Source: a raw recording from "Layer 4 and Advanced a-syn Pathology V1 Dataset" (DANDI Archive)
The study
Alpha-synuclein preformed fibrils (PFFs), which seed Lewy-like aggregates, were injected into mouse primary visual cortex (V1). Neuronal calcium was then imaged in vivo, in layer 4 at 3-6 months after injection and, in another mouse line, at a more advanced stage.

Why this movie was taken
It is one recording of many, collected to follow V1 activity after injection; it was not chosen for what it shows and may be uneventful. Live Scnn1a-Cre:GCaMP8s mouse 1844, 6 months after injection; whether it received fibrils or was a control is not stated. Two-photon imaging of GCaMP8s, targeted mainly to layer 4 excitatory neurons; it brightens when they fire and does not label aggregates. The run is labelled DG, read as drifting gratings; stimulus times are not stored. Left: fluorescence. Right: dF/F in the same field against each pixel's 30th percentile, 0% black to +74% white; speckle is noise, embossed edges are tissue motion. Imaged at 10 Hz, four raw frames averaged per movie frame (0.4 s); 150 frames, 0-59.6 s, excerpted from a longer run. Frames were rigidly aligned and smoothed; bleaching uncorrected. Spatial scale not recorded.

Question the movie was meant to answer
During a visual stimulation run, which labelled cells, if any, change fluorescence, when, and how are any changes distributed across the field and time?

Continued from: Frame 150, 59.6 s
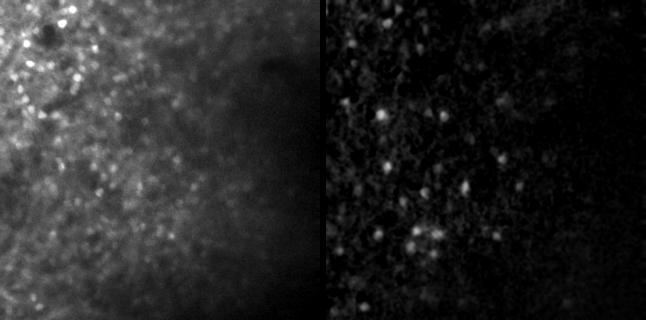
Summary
Layer 4 excitatory neurons receive visual input from the thalamus and from one another. Their spikes let calcium in, and GCaMP8s reports it with a fast rise and slower decay. Over 60 s, firing passed among small, mostly scattered sets of neurons, recruited in waves about 4 s or a multiple of 4 s apart, such as those near 3.6, 7.6-8.4, 15.2-16.0, 23.2, 27.2-28.0, 34.4-34.8, 39.2-40.0, 46.8, 51.6 and 54.4-54.8 s. Some neurons brightened briefly, while others stayed bright for about 3 s, such as a strongly labelled cell at 27.2-30.8 s and a labelled-side cell at 35.6-38.8 s, probably through repeated spiking. Neighbours often differed in timing, but lower-central groups lit together near 40, 54 and 59.6 s. Between waves the population became nearly quiet, notably at 20.4-22.0, 30.0, 33.6, 46.0, 49.6 and 56.8 s. A diffuse signal rose and fell at the same 4 s rhythm. Because its swings were larger where labelling was brighter, pooled dendritic and axonal activity is the best explanation for most of it; a smaller uniform part could be stray or out-of-focus light, and movement mattered at a few moments, chiefly 10.4, 13.6, 32.0, 34.4 and 46.4 s.

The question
The movie answers this largely for the population and partly for single cells. It shows clearly that some labelled cells change fluorescence, and when. The active set differs from wave to wave. At 35.6 and 45.6 s somata stay bright against a dark background, the strongest evidence for individual firing. Responses are sparse, staggered and mostly scattered, with occasional local groups; the largest set is at 54.8-55.6 s. Fewer appear on the weakly labelled side, where detection is poor. Of 420 somatic onsets, 45% fall in the busiest 1.2 s of a 4 s cycle and 12% in the quietest 1.2 s, which would fit gratings shown about every 4 s. Without stimulus times or a known treatment, the movie cannot show which grating drove which cell, orientation tuning, or any fibril effect.

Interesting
1. Some neurons rejoin later sets. Signals recur at matching positions for the isolated cell (0.0, 34.4-36.4 s), a central cell (16.4, 43.2 s), a strongly labelled edge cell (27.2-30.8, 50.0-51.6 s), a cell below the vessel (45.6, 54.8 s) and a labelled-side cell (35.6-38.8, 59.6 s). This could reflect a repeated preferred grating or high spontaneous firing. I am confident of the recurrence, but not of its cause. Traces aligned to stimulus times over many repeats would test it.

2. Lower-central neurons sometimes light together (39.6-40.8, 52.8-56.0, 59.2-59.6 s). They could share thalamic input or recurrent connections, and weak local clustering of tuning is known in mouse V1 (PMC4974656), though overlapping processes may inflate this. Confidence is moderate to low. Neuropil-corrected noise correlations plotted against distance, with shuffled controls, would help.

3. The 4 s rhythm is probably stimulus-locked. It appears in background-subtracted somata as well as in the diffuse signal, whose uniform part, where monitor light would show, lacks it. Of four other grating runs in this dataset, three show a 4 s rhythm in the field-wide signal, two of them in somatic onsets too; one from another mouse does not, and nor does a spontaneous run. In layer 2/3 of mouse V1, neuropil responds to gratings more reliably than nearby somata (PMC5519560), which would fit the strong diffuse swings. Confidence is fairly high for the rhythm and moderate for its visual cause. Stimulus times, pupil and running records and a calcium-insensitive reference fluorophore would settle it.

